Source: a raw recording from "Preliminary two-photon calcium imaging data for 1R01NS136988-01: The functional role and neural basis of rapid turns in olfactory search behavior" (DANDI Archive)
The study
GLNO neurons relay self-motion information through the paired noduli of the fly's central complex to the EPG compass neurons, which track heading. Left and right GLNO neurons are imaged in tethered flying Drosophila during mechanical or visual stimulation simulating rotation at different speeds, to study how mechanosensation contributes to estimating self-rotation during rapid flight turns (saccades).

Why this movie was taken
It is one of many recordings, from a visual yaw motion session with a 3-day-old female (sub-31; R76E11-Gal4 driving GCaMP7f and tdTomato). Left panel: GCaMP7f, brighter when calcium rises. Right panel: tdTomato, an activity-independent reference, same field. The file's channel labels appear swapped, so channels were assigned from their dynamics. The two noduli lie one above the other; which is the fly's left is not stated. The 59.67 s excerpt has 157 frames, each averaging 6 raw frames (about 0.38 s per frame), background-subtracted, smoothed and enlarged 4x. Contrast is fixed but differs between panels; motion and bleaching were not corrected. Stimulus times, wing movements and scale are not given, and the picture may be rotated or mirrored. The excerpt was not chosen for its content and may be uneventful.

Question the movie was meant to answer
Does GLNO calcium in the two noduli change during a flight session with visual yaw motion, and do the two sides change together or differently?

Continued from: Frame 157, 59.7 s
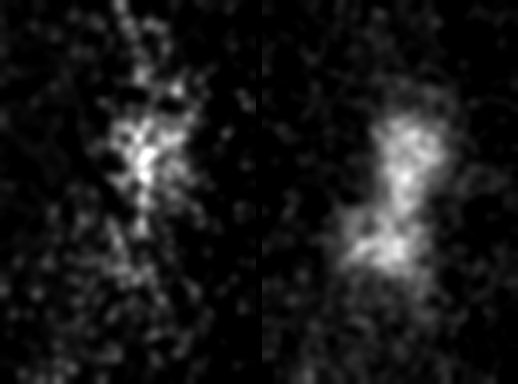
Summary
GLNO neurons carry self-motion signals into the paired noduli. In other work, they synapse there onto PEN neurons (PMC9477501), which shift the EPG heading signal. GCaMP7f reports calcium in their terminals, and tdTomato shows whether those terminals stay in view. Over this minute GLNO activity was mostly one-sided and changed sides repeatedly, each active side being roughly three times brighter than when quiet. A lower bias (0.4-2.7 s) gave way to an upper one (3.1-9.9 s, with gaps). A one-frame shared rise at 11.1 s led into lower (11.5-12.6 s), upper (13.0-13.8 s) and lower (14.5-16.4 s) episodes. After a quiet period (16.8-20.3 s), upper drive dominated with pauses until 34.4 s. A lower episode (36.3-38.3 s) was joined by the upper side for one frame at 36.7 s. Mostly quiet seconds led to a short lower episode at 44.4-44.8 s and strong upper drive at 45.9-47.4 s. The sides then exchanged quickly: lower at 52.0-52.8 s, upper from 53.2 s with the lower still raised until 53.9 s, lower at 57.0-58.1 s and upper from 58.5 s. This probably reflects a signed rotation signal that often returns near zero.

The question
The movie answers this partly. GLNO calcium clearly changes in both noduli, and the sides mostly change differently: the lower terminals are bright and the upper weak at 14.9 s, the reverse holds at 47.4 and 59.7 s, and both are faint at 32.5 s. Over the minute the two sides are moderately anticorrelated (r about -0.45). The upper side leads for about 25 s, the lower for about 13 s, and both are low for about 19 s. Both are clearly raised only briefly, mainly at 11.1, 36.7 and 53.2-53.9 s. tdTomato shows both fields throughout and differs by only about 10% between active and quiet states, so lost focus does not explain the bias. It does rise slightly on whichever side is active, here and in four other flies, probably from GCaMP7f light leaking into that channel, so it is not a perfectly activity-independent reference. The movie cannot show whether visual yaw caused any change: without stimulus or wing records, attempted turns remain possible, and a fly given mechanical stimulation shows similar alternation. Left and right are unassigned, and active inhibition cannot be seen below the dim baseline.

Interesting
First, the two sides are not a strict seesaw. Both can be low for seconds, and one sometimes fades before the other rises (13.8-14.5 and 56.2-57.0 s), but at 3.1 and 13.0 s they cross directly and at 53.2-53.9 s they overlap. The two sides may be driven separately around a near-zero state. Confidence is moderate, because noise and indicator decay blur the order. Faster imaging or paired recordings could test it.

Second, brief upper pulses accompany the start of two lower episodes, at 11.1 s with both sides rising together and at 36.7 s one frame after the lower side. The tissue had moved in both, but it also jumps without any clear rise, as at 17.6 and 42.5 s, or with one side alone, as at 45.9 s. A common drive, perhaps from flight or arousal, is possible but weakly supported. Motion-corrected imaging aligned to wing records would test this.

Third, upper activity takes about twice as much time as lower, and its episodes seem longer. This could reflect a turning preference, uneven stimuli or unequal sampling of the two noduli. Confidence is low to moderate. Balanced yaw in both directions, repeated across flies with leak-corrected reference signals, would separate these.

